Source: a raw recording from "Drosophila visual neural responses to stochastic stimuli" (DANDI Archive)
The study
The authors alter ion channel expression in single cell types of the fly motion-detection circuit and ask how the timing of excitatory and inhibitory inputs relates to speed tuning. T4 (light edges) and T5 (dark edges) are direction-selective neurons.

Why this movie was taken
It is one of many recordings collected to compare manipulated flies with controls. By its label (T4T5_GC6f_Slo), this female is a genetic control carrying the slo overexpression transgene with no target cell type. Two-photon imaging (930 nm) of the optic lobe of a living fly; T4 and T5 express GCaMP6f, brighter when calcium rises. Left: fluorescence, fixed contrast. Right: dF/F against each pixel's 25th percentile in this clip, -39.8% (black) to +393.1% (white), dim pixels damped. Excerpt: raw frames 1-780 of 12762, 4 averaged per frame, 195 frames, 0-59.69 s (about 0.31 s apart) at the stated 13 Hz; the series header says 3 Hz, taken to be an error. Averaging blurs fast events. Smoothed by 1 px, enlarged 2x; apparently already motion-corrected, so jumps or black margins may occur. Stripes or uniform flicker are probably stray stimulus light. Visual stimuli were used in the session, but what was shown during this clip is not stored. Scale not recorded; orientation uncertain.

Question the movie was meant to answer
How does calcium in T4 and T5 neurons of a control fly change over time and across the field during a visual-stimulus session?

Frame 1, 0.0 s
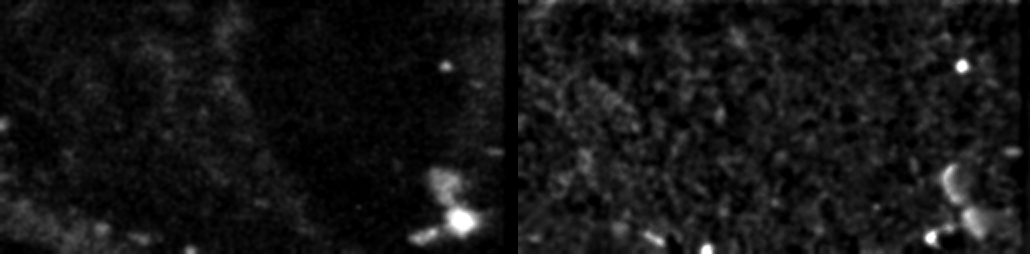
T4 and T5 neurons compute the direction of motion in the fly's optic lobe. From other work, T4 dendrites in the medulla sample light edges and T5 dendrites in the lobula sample dark edges. Each cell compares excitatory and inhibitory inputs from neighbouring points in visual space, so their relative timing shapes the preferred direction and speed. Both send axons to four direction-specific layers of the lobula plate. Excitation opens calcium channels, and GCaMP6f reports the calcium rise with a lag of tenths of a second. The slo gene encodes a calcium-activated potassium channel that can speed repolarization; with no target cell type to express the transgene, this fly should show the circuit's ordinary responses.

The T4/T5 population looks close to rest now: faint GCaMP6f fluorescence outlines probable neuropil beside a nearly unlabelled region, and dF/F there is only grainy, without a coherent band or patch of active terminals. The enlarged area looks like noise in this dim tissue. A few compact bodies near one edge are far brighter; they could be strongly labelled somata or neurites, or autofluorescent tissue. Their crescent-shaped dF/F suggests a small displacement rather than a calcium rise, so I would not yet call them active.

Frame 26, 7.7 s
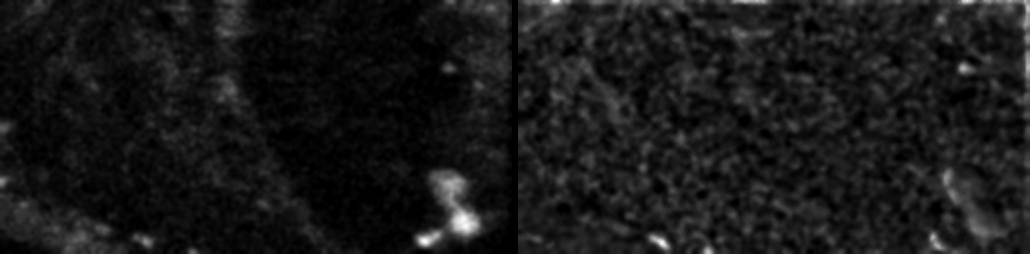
The T4/T5 population stays near rest through these eight seconds. Dim GCaMP6f fluorescence still marks the neuropil border, and dF/F shows no sustained band or patch, as would be expected if a moving edge were driving terminals of one direction preference together. A faint oblique line in the dim neuropil comes and goes; it may be a thin neurite or layer boundary shifting in and out of focus, and is too weak to call a calcium event.

The clearest change is a lone punctum near the bright bodies, whose dF/F stays high until about 3.7 s and is much lower by 5.2 s. Calcium could fall in a single varicosity, but the image margin changes in the same interval and the bright bodies' dF/F weakens too. The brain therefore probably shifted slightly, which strengthens the earlier displacement reading. This quiet could mean no effective motion stimulus, or responses too weak or brief to survive averaging.

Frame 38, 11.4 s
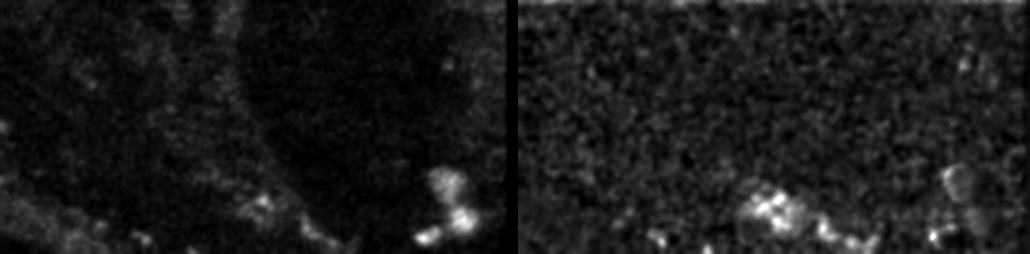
A local group of T4/T5 processes has just become strongly active, the first vigorous calcium response in this clip. At 11.1 s this part of the neuropil is still at baseline; by 11.4 s a cluster of puncta and a beaded trail along the border with the unlabelled region brighten together, in raw fluorescence and strongly in dF/F. The bright bodies barely move between those times, so displacement is an unlikely cause. The puncta are probably varicosities or terminals of several neighbouring cells, where depolarization has opened calcium channels.

Because T4/T5 arrays are retinotopic, a compact active patch beside silent tissue fits an edge crossing a small part of visual space, though the stimulus is unknown and spontaneous activity remains possible. Two smaller, slower rises come first. From about 8.3 to 10.2 s one patch higher in the neuropil and another inside the unlabelled region brighten in raw fluorescence, the neuropil patch peaking at 9.5 s. Tissue elsewhere at the same level stays flat, whereas stray light should brighten the whole line, so these are probably weak calcium rises in two fixed groups of processes. The earlier quiet therefore did not reflect unresponsive cells or failed GCaMP6f here.

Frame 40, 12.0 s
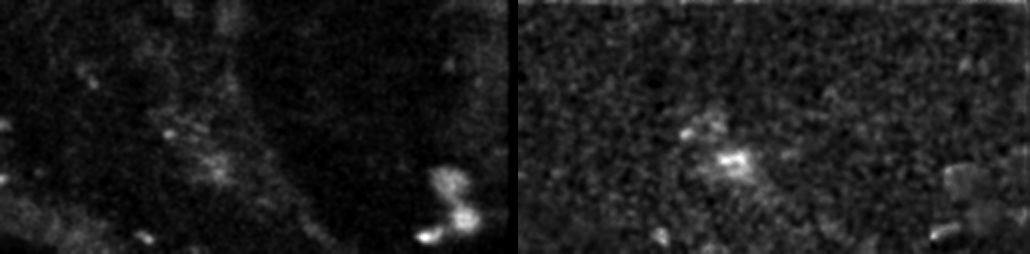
Calcium activity is now travelling through the T4/T5 array: new processes switch on as those active at 11.4 s fall back. By 11.7 s an elongated band deeper in the neuropil has lit up while the original puncta and the beaded trail fade. By 12.0 s the trail and first cluster are near baseline, and the signal sits in a bright patch farther along, with a weaker group beyond it. The bright bodies hold their position, so this is not tissue movement.

In a retinotopic array, such a sequence is best explained by neighbouring cells being depolarized in turn as an edge moves across the eye, which strengthens the earlier reading. Spontaneous spread is less likely but cannot be excluded without the stimulus record. Each site's dF/F falls strongly within about 0.3–0.6 s, near the limit set by GCaMP6f decay and frame averaging, so the voltage response is probably briefer. The two groups at 12.0 s could be separate layers or branches; their identity is unresolved.

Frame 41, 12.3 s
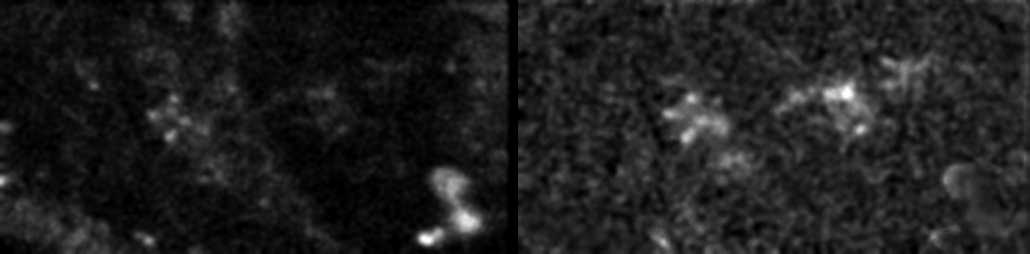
T4/T5 activity keeps moving through the array, and a second, separate set of processes has now switched on. The patch that dominated at 12.0 s has lost most of its dF/F, while the weaker group beyond it has grown into a cluster of bright puncta. This handover continues the earlier sequence and fits neighbouring cells being depolarized in turn.

At the same time, a beaded neurite ending in a branched tuft, and a fainter spray of fine branches beyond it, light up inside the region I had called nearly unlabelled. That region does contain fine GCaMP6f-expressing processes, too dim at rest to see. They appear in raw fluorescence too, and the bright bodies shift only slightly, so a calcium rise is more likely than movement, although a small focus change could contribute.

The tufts may be dendrites of T4/T5 cells driven by the same edge as the puncta, or arbors of other cells in another layer; the frames do not show a connection.

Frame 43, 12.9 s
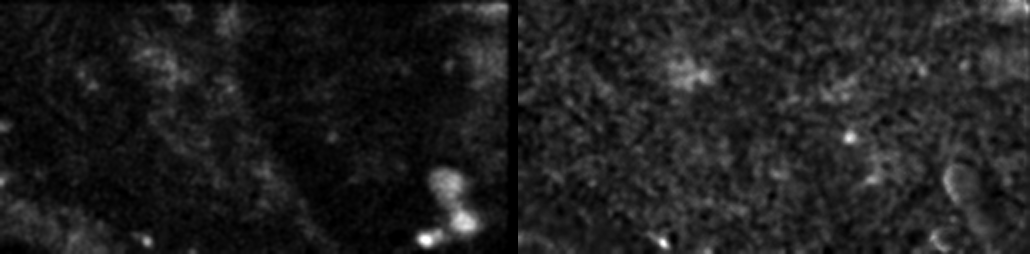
T4/T5 activity peaks and then collapses, after one more step of travel. By 12.6 s the puncta that dominated at 12.3 s have dimmed, and a compact group farther along the same neuropil has lit up. In the second region, the beaded neurite strengthens while the lower part of its tuft fades, and the more distant spray condenses into a short, bright band. Nearby resting puncta hold their positions, so the handover between groups reflects calcium more than tissue movement.

This shared timing suggests both regions receive the same drive, probably one edge reaching new points in visual space, but not that they belong to the same cells.

By 12.9 s the neurite and far branches are near baseline and the newest patch keeps only a modest dF/F. Calcium clearance after brief input explains this well; the edge may have left the imaged cells' receptive fields. A lone punctum beneath the tuft now stands out, perhaps a single varicosity, but one frame cannot settle that.

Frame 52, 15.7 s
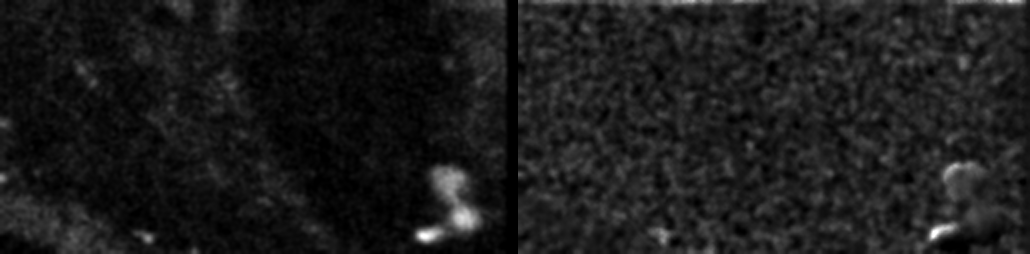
The T4/T5 array returns to rest after one last small step, ending a response that lasted about two seconds. By 13.2 s the patch active at 12.9 s is only a haze, and a punctum with a neighbouring short process lights up at the far margin of the neuropil, where the next step of the sweep would fall. They fade gradually and are near baseline by 14.8 s. A small tissue shift exposes this margin at the same time, but the margin stays near baseline at 15.4 s, when the tissue is similarly shifted, so a calcium rise is the better explanation. Their slower fade, compared with the 0.3–0.6 s of earlier sites, may reflect longer drive or slower clearance.

No further group takes over through 15.7 s. Pumps and exchangers probably cleared the calcium once synaptic drive stopped, while GCaMP6f released its bound calcium. The absence of a second wave fits one edge passing once, though a stimulus these cells do not prefer could also follow unseen.

The lone punctum beneath the tuft was probably a real, brief calcium rise in one varicosity: it is absent at 14.5 s, when the bright bodies sit as they did at 12.9 s.

A short curved process deeper in the neuropil is visible in dF/F at 13.8, 14.2 and 15.4 s but not at 14.8 or 15.7 s, switching as the bright bodies' crescents change sides. That points to small brain movements rather than repeated firing.

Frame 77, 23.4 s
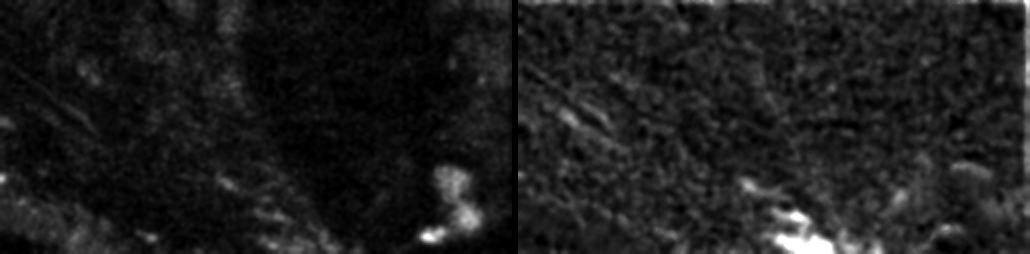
The T4/T5 array stays at rest for more than six seconds, then a second local calcium response begins between 22.2 and 23.4 s. Until then dF/F is only grainy, apart from crescents on the bright bodies that come and go with small shifts. By 23.4 s several puncta and short processes light up where the neuropil border runs toward the bright bodies, clearly in raw fluorescence and strongly in dF/F. The neighbouring neuropil stays dim, as expected if an edge has entered a few cells' receptive fields and their depolarization has opened calcium channels. A weaker patch appears across the unlabelled region.

The brain has also moved slightly: the image margin brightens and the bright bodies regain thin crescents. Movement alone probably cannot explain such a strong cluster, but it could reveal the thin parallel neurites deeper in the neuropil, so I would not count those as active. A response about 12 s after the first hints at a repeated stimulus, though two events cannot show it.

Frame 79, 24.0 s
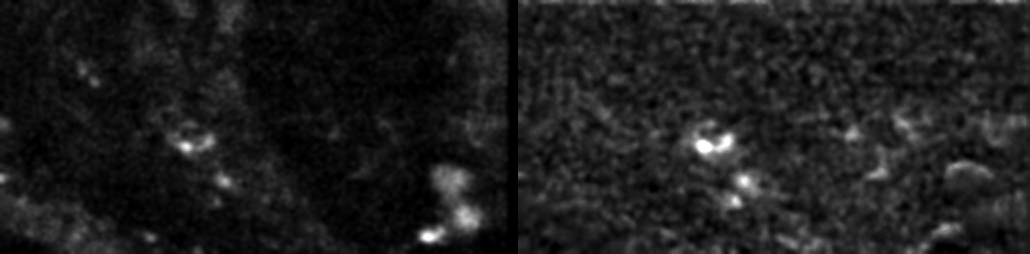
The second response is now travelling through the T4/T5 array, much as the first did. By 23.7 s the cluster near the neuropil border has lost most of its dF/F, while a punctum farther from the bright bodies, only modestly active at 23.4 s, peaks beside a smaller one. By 24.0 s both have dimmed in place and a curved group of varicosities deeper in the neuropil has lit up. That fixed position shows calcium falling within the same processes rather than tissue sliding past, and the stepwise handover again fits neighbouring cells being depolarized in turn by a moving edge.

Across the dim region, a small branched tuft lights up at 23.7 s and fades as weaker spots appear beyond it, advancing away from the same tissue edge. A second paired response strengthens the case for shared drive, though not for shared cells.

The deep parallel neurites have vanished without any such sequence, consistent with a focus shift.

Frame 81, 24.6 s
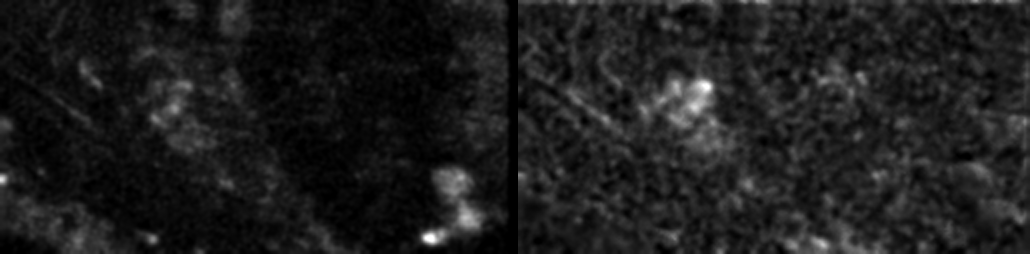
The second response takes another step through the T4/T5 array, now more diffusely. At 24.3 s the curved group of varicosities is still active but dimmer, its signal spread into a fuller arch, while fainter processes beside it, farther from the bright bodies, begin to light up. By 24.6 s those processes carry the strongest dF/F and the first group is only a haze. This overlap would be expected if neighbouring T4/T5 cells have overlapping receptive fields, with slow GCaMP6f decay stretching each response. The direction of travel is unchanged, fitting one edge still moving across the eye.

Across the dim region, the tuft and spots fade by 24.6 s, leaving weak signal slightly farther on, near the noise.

The deep parallel neurites have reappeared as the bright bodies' crescents weaken, again suggesting a small focus shift rather than firing. That shift may contribute to the blurrier patch, but cannot easily explain its stepwise handover.

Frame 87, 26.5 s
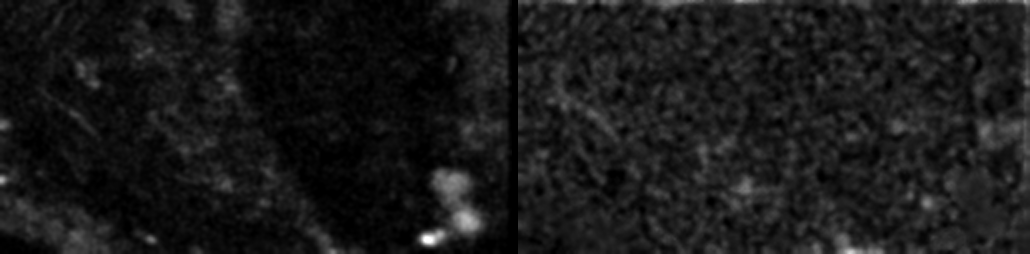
The second response has ended as a sweep in the main T4/T5 neuropil, leaving only sparse, local calcium signals. The diffuse patch loses most of its dF/F by 24.9 s, within one averaged frame, so synaptic drive had probably already fallen and left little slow tail. Two small puncta at its edge nearer the bright bodies outlast it, fading after 25.5 s, and processes where the border meets the bright bodies keep a modest signal through 26.5 s; these may have slower clearance or later input.

Across the dim region, a punctum and a weaker partner switch on at 25.5 s and hold their positions through 26.2 s before fading, so a calcium rise is more likely than tissue sliding past. At 26.2 s another punctum brightens along the neuropil. These sites lie back toward the bright bodies, against the earlier travel. A weak return sweep is possible, but so few puncta could equally be spontaneous activity.

One deep neurite stays bright from 24.6 to 26.5 s, strongest at 25.5–25.8 s, rather than flickering with each small shift. Sideways movement cannot explain that; slow calcium in one fibre or a sustained small focus change could.

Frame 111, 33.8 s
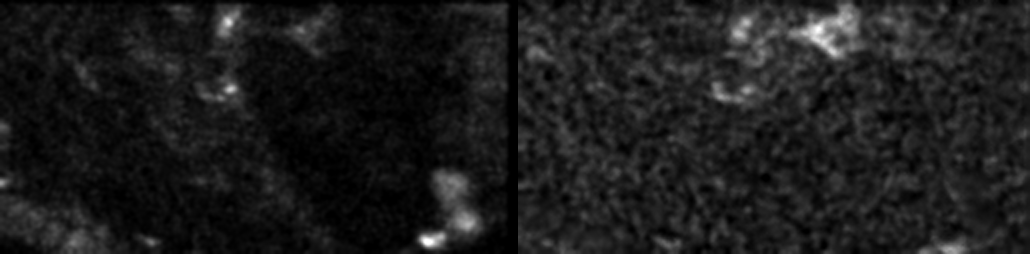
The T4/T5 array starts a third strong response at the end of this interval, now in the part farthest from the bright bodies. At 33.2 s it is at baseline. At 33.5 s a short border process at that far end and a thin strand across the dim region light up; by 33.8 s a curved beaded process nearer the bright bodies has joined, while the strand has become a branched tuft. All appear in raw fluorescence as well as dF/F, and the bright bodies hold still, so a calcium rise is more likely than movement. The order suggests an edge entering at the far end and heading toward the bright bodies, opposite to the second response. Onset comes roughly 10 s after the second, strengthening the case for a repeated stimulus.

Earlier, the dim region responds alone: a tuft active at 28.9 s is strongest at 29.8 s, becomes a more diffuse patch slightly nearer the bright bodies, and is gone by 31.1 s. The main neuropil stays at its quiet level throughout, so the two regions need not respond together, perhaps because they differ in preferred direction, contrast or receptive field position. A few weak patches in the main neuropil at 31.4–32.0 s coincide with a brain shift and are uncertain.

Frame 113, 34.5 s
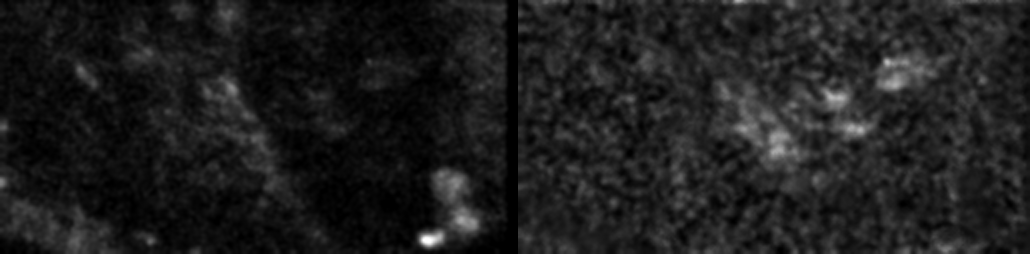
The third response now sweeps through the T4/T5 array toward the bright bodies, opposite to the second, and it uses different processes. By 34.2 s the farthest border puncta fade while the curved process strengthens and recruits neighbouring varicosities; by 34.5 s that cluster has dimmed and a diffuse patch farther down the border has taken over. This path hugs the border with the dim region. The parallel strip deeper in the neuropil, which carried the first two sweeps, stays close to baseline, just as this border strip did during them.

In other flies, T4/T5 axons of one preferred direction share one lobula plate layer, and layers 1 and 2, like layers 3 and 4, prefer opposite directions (PMC5582866). Two neighbouring layers of that kind, each driven by an edge moving its preferred way, would explain the switch of strip with direction; which pair they are cannot be told here.

Across the dim region, the tuft fades as two patches appear nearer the bright bodies, following the same direction. A third group, beyond the tuft, switches on at 34.2 s and persists and broadens at 34.5 s, perhaps another layer sharing the drive.

The bright bodies hold their positions apart from a faint transient outline at 34.2 s, so movement cannot explain the handover, though slight defocus may soften the final patches.

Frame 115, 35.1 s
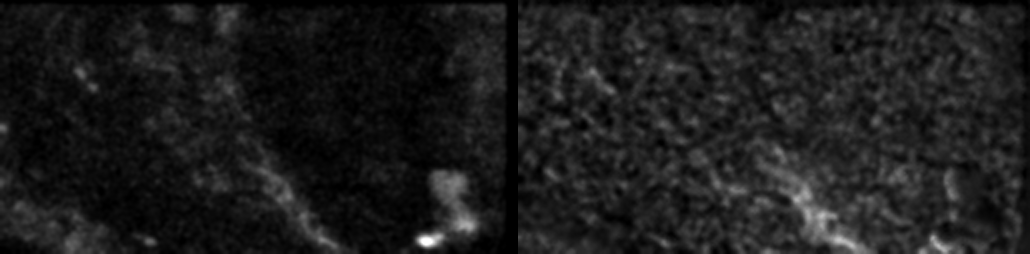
The third response takes two more steps through the T4/T5 array toward the bright bodies. By 34.8 s the diffuse border patch has largely faded, and sharp puncta just beyond it, with a lone punctum deeper in the neuropil, peak in raw fluorescence and dF/F. The bright bodies stay in place, so this handover is probably calcium, as expected if the edge has reached the next cells' receptive fields.

By 35.1 s those puncta are gone and a longer, weaker band of thin processes runs along the border nearer the bright bodies. The sweep is probably continuing there. The bright bodies regain faint crescents and the image margin darkens, but they move less than between the earlier steps of this sweep, so movement or a focus change could add to this signal without explaining it.

Across the dim region, the third group is gone by 34.8 s and the two patches by 35.1 s, so drive there seems to have ended first.

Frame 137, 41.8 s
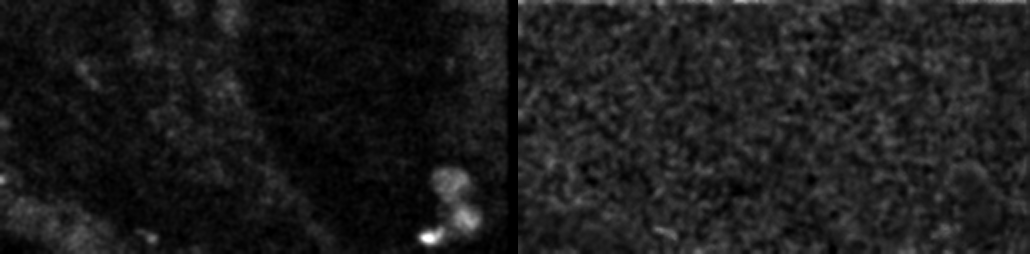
The third response takes a last step through the T4/T5 array and then ends. At 35.4 s the end of the border nearest the bright bodies, where it leaves the imaged field, reaches its highest calcium of the sweep, clear in raw fluorescence and dF/F, while the band behind it has faded. That end is weaker at 35.7 s and near baseline by 36.3 s, although a faint line of GCaMP6f still marks the same border in raw fluorescence. The processes therefore stayed near the imaging plane while their calcium fell. The bright bodies shift at 35.4 s, so movement may add a little, but the band seen at 35.1 s now reads as a real part of the sweep.

No coherent patch then appears in either region through 41.8 s. Such quiet between sweeps suggests little spontaneous activity and cells waiting for effective motion. The short streak at 41.8 s lies on a punctum already visible at rest and comes with faint outlines around the bright bodies, so slight displacement explains it better than calcium. Onsets 10–12 s apart would predict another response near 45 s, a useful test of a repeated stimulus.

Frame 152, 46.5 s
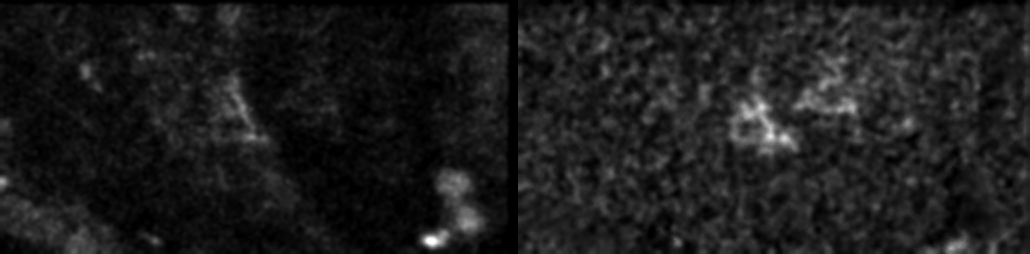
The T4/T5 array starts a fourth response at 45.8–46.5 s, after about ten quiet seconds. The dim region leads: a short process there brightens at 45.8 s and becomes a tuft by 46.2 s, when a single border punctum lights up at the same level. By 46.5 s both regions are active closer to the bright bodies, the border strip with a straight neurite and a small mesh of connected processes, the dim region with a broader branched tuft. The bright bodies keep only a small edge signal, already present at 43.4 and 44.9 s without any border response, so a calcium rise explains this better than movement.

This order indicates an edge moving toward the bright bodies again, along the same border strip as the third response. Activity in the dim region before the neuropil may mean that its cells look at a slightly earlier point on the edge's path.

The onset fits the prediction of about 45 s. Four onsets, spaced roughly 10–12 s apart, make a repeated stimulus more likely than spontaneous activity, although only the stimulus record can confirm it.

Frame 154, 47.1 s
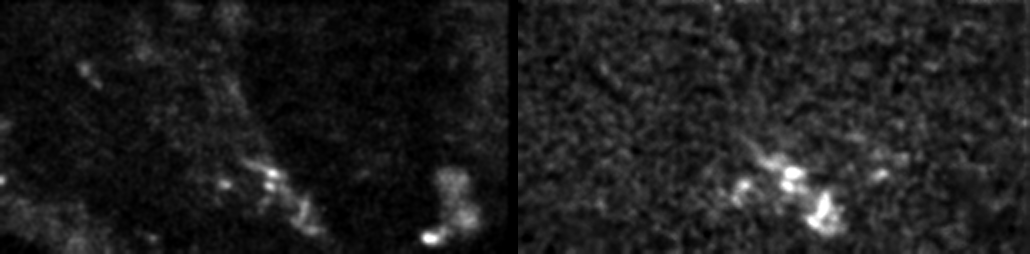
The fourth response continues through the T4/T5 array toward the bright bodies, along the border strip. The straight neurite and mesh lose their sharp signal by 46.8 s, giving way to a weak, diffuse patch slightly farther along the border. By 47.1 s that patch has gone, and a string of puncta and short processes beyond it is strongly active in raw fluorescence and dF/F, with a smaller group deeper in the neuropil. The bright bodies shift only slightly, too little to explain this handover.

The third response showed a similar order about 12.3 s earlier, in largely the same places: a diffuse patch, then sharp puncta with a deeper partner. The strip that carried the first two sweeps again stays near rest along most of its length. The same groups of cells were therefore probably driven again by an edge moving the same way, which strengthens the case for a repeated stimulus. The diffuse step may reflect fine or out-of-focus branches.

Across the dim region, the tuft gives way to two puncta, then to a spot nearer the bright bodies, again suggesting shared drive.

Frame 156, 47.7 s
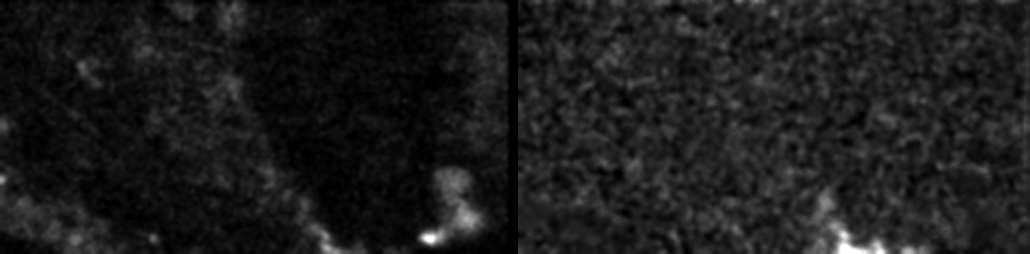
The fourth response takes its next step through the T4/T5 array toward the bright bodies and reaches the edge of the imaged field. By 47.4 s the border puncta and their deeper partner lose much of their dF/F, while processes farther along the border become strongly active. By 47.7 s only those last processes remain bright, in raw fluorescence as well as dF/F. A short upright process between the two groups dims in place, so calcium is falling within fixed processes as the edge apparently drives later cells.

The bright bodies shift slightly at 47.4 s with a thin oblique outline beside them, so movement may add to the marginal signal, though it cannot easily explain the ordered handover. The third response ended in the same way, its sharp puncta followed by a border band that reached the same end of the strip.

Across the dim region, the last spot is gone by 47.4 s. Activity beyond the field cannot be followed.

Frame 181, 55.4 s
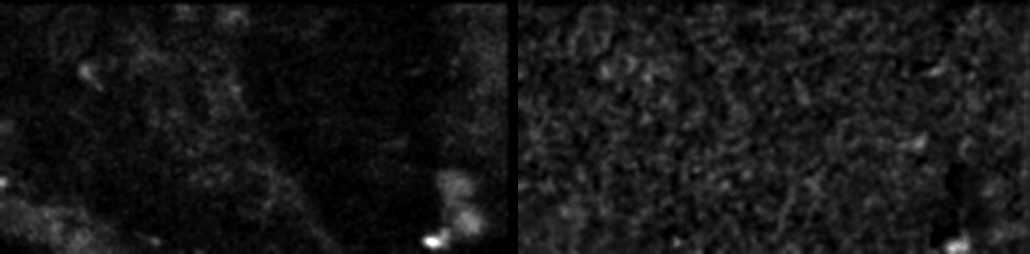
The fourth response has ended in the T4/T5 array: strong dF/F leaves the border strip by 48.3 s, with only a weak return in its end nearest the bright bodies around 49.2–49.8 s. A straight neurite deeper in the neuropil then carries the strongest signal. It brightens from 48.3 s, peaks at 48.6–48.9 s in raw fluorescence and dF/F, and declines over about three seconds, leaving a faint resting trace by 51.7 s. This decline is several times slower than at the puncta, and the fibre's brightness does not follow sideways brain movement, so calcium is the better explanation, though a slow focus change remains possible. It may be an axon or connecting fibre of one cell or a small bundle, driven late in the sweep or firing spontaneously; slower decay could reflect longer drive or weaker clearance in a fibre.

The array is otherwise mostly quiet. At 54.8 s a small process in the dim region beside the bright bodies brightens and stays faintly visible through 55.4 s, with a hazy group in the lower main neuropil at 54.8 s only. The tissue shifts at the same time, so I would count this as a possible weak response, not yet as the fifth, due at about 56–58 s.

